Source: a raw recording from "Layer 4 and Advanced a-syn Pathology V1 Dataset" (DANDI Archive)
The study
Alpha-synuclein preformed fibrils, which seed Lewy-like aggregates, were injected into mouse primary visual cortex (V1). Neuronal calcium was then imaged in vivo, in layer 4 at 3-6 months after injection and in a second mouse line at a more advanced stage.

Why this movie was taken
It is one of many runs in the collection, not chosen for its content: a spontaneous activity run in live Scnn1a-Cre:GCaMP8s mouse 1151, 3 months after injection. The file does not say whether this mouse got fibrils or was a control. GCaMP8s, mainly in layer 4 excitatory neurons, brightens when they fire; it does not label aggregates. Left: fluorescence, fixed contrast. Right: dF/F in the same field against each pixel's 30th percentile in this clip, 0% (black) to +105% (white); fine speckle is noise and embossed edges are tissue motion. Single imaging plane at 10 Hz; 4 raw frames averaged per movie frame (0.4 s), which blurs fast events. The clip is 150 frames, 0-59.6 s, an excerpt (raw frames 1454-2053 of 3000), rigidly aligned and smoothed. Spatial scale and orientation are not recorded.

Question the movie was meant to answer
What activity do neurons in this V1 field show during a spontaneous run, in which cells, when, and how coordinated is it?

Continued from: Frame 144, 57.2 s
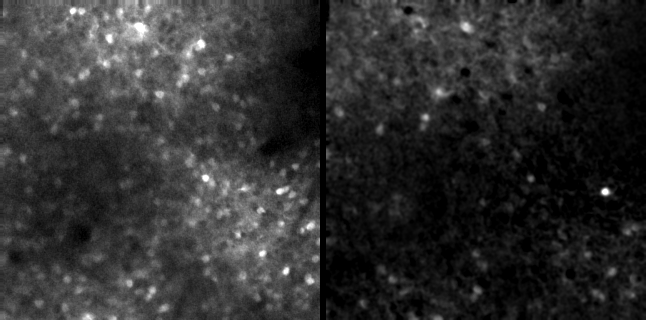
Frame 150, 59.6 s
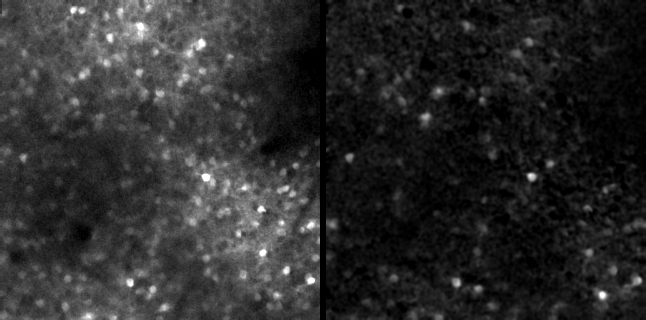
Layer 4 ends the clip in another handover between scattered neurons as diffuse activity wanes. The upper-field haze peaks around 57.6 s and has lost more than half its rise by 58.8 s. The bright upper soma keeps rising until 58.0 s and then fades gradually, outlasting the haze, so it was probably a real burst, although tissue motion overlapped its onset. The intense cell toward the right edge, briefly distorted by motion, holds until 58.4 s and then declines to about a third of that by 59.6 s as its spiking slows.

As the haze thins, a lower-right corner neuron strengthens from 58.8 s, firing again after its long bout around 46-51 s, and a lower-border cell climbs. A left-edge soma appears at 59.2 s, and the cell at the upper edge of the lower-right patch jumps at 59.6 s, another return to firing. Diffuse signal is falling at that last step, so a general brightening cannot explain the jump. Two upper-left cells persist throughout.

The upper-border dark spot, the pair's right member, remains after the haze thins, as expected for a quiet neuron. Across the clip, this movie shows sparse, staggered firing with occasional partial local overlap, one widely shared wind-down near 42 s, but no secure field-wide synchronous burst.

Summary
Layer 4 excitatory neurons relay thalamic input to V1 and excite one another under inhibitory restraint. Their spikes admit calcium, which GCaMP8s reports. Here, small changing sets of neurons fire against a mostly quiet population. Activity is scattered at 0 s. At 14.8 s an upper-border neuron bursts, with signal in its processes, and from 16.0 to 17.6 s upper-central cells build overlapping plateaus that unwind by about 24 s. Two distant neurons escalate together at 26.4 s and diverge from 27.6 s, while neighbouring somata form an active chain. Touching upper-left cells peak in sequence at 37.2-37.6 s. From 41.6 s many long-active cells wind down together, and by 46-50 s a different set has replaced them. Several groups overlap at 52.8-54.4 s before activity disperses again. Plateaus probably need repeated spikes.

Diffuse signal rises and falls by about a tenth many times. Bright inactive somata follow these swings weakly, about a fifth as strongly over the clip, so a light-level change does not explain them. Pooled neuropil calcium is the likeliest main source, with small focus changes added, especially near 43.6 and 57.6 s.

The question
Partly answered. Scattered neurons throughout the field show spontaneous calcium transients, from brief bursts to plateaus lasting seconds. Of 91 cells that were strongly active at some time, a median of six and at most fifteen exceeded 35% dF/F above their surroundings at once. Coordination of onsets is weak: the clusters at 16.0 and 26.0-26.4 s and the largest one, at 43.2 s, are no bigger than expected when the cells' traces are shifted in time at random. The clearest shared event is an offset: of sixteen cells active from 38 to 41 s, about three quarters lost over half their signal by 42.8 s, and none was among the cells active from 46 to 50 s. Some neurons return, such as a lower-right corner cell active at 42.0, around 46-51 and at 59 s. No field-wide synchronous burst is secure. Single spikes, sub-0.4 s order, behavioural state and any effect of alpha-synuclein cannot be determined.

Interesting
1. Neighbouring somata in the lower chain share long active periods from about 26 to 42 s, yet brighten and fade on separate schedules within them. Across the field, cells within about three soma widths share slow activity slightly more than randomly paired cells, but not frame-to-frame changes. A common slow input would fit; the effect is small. Longer recordings with motion correction and neuropil subtraction would test this.

2. A few somata in the lower-right patch are bright in every frame shown but have little dF/F, and such cells look like dark holes whenever neuropil brightens. They could express more sensor, hold high resting calcium, or fire steadily enough to raise their own baseline. The pattern is clear; the cause is not. Longer recordings, calcium-independent excitation, nuclear-filling checks and post hoc phospho-synuclein staining of the same cells would separate these.

3. The wind-down near 42 s replaces the active set. Former leaders fall back to the quiet level they had in the first 12 s, so they probably stopped firing rather than left the plane. I am fairly confident of the turnover, not of its cause; a change in arousal or inhibition is a guess. Joint wind-downs also occur in another run from this mouse and in one from a different mouse, so this is not special to the clip. Pupil and locomotion tracking would test the arousal idea.

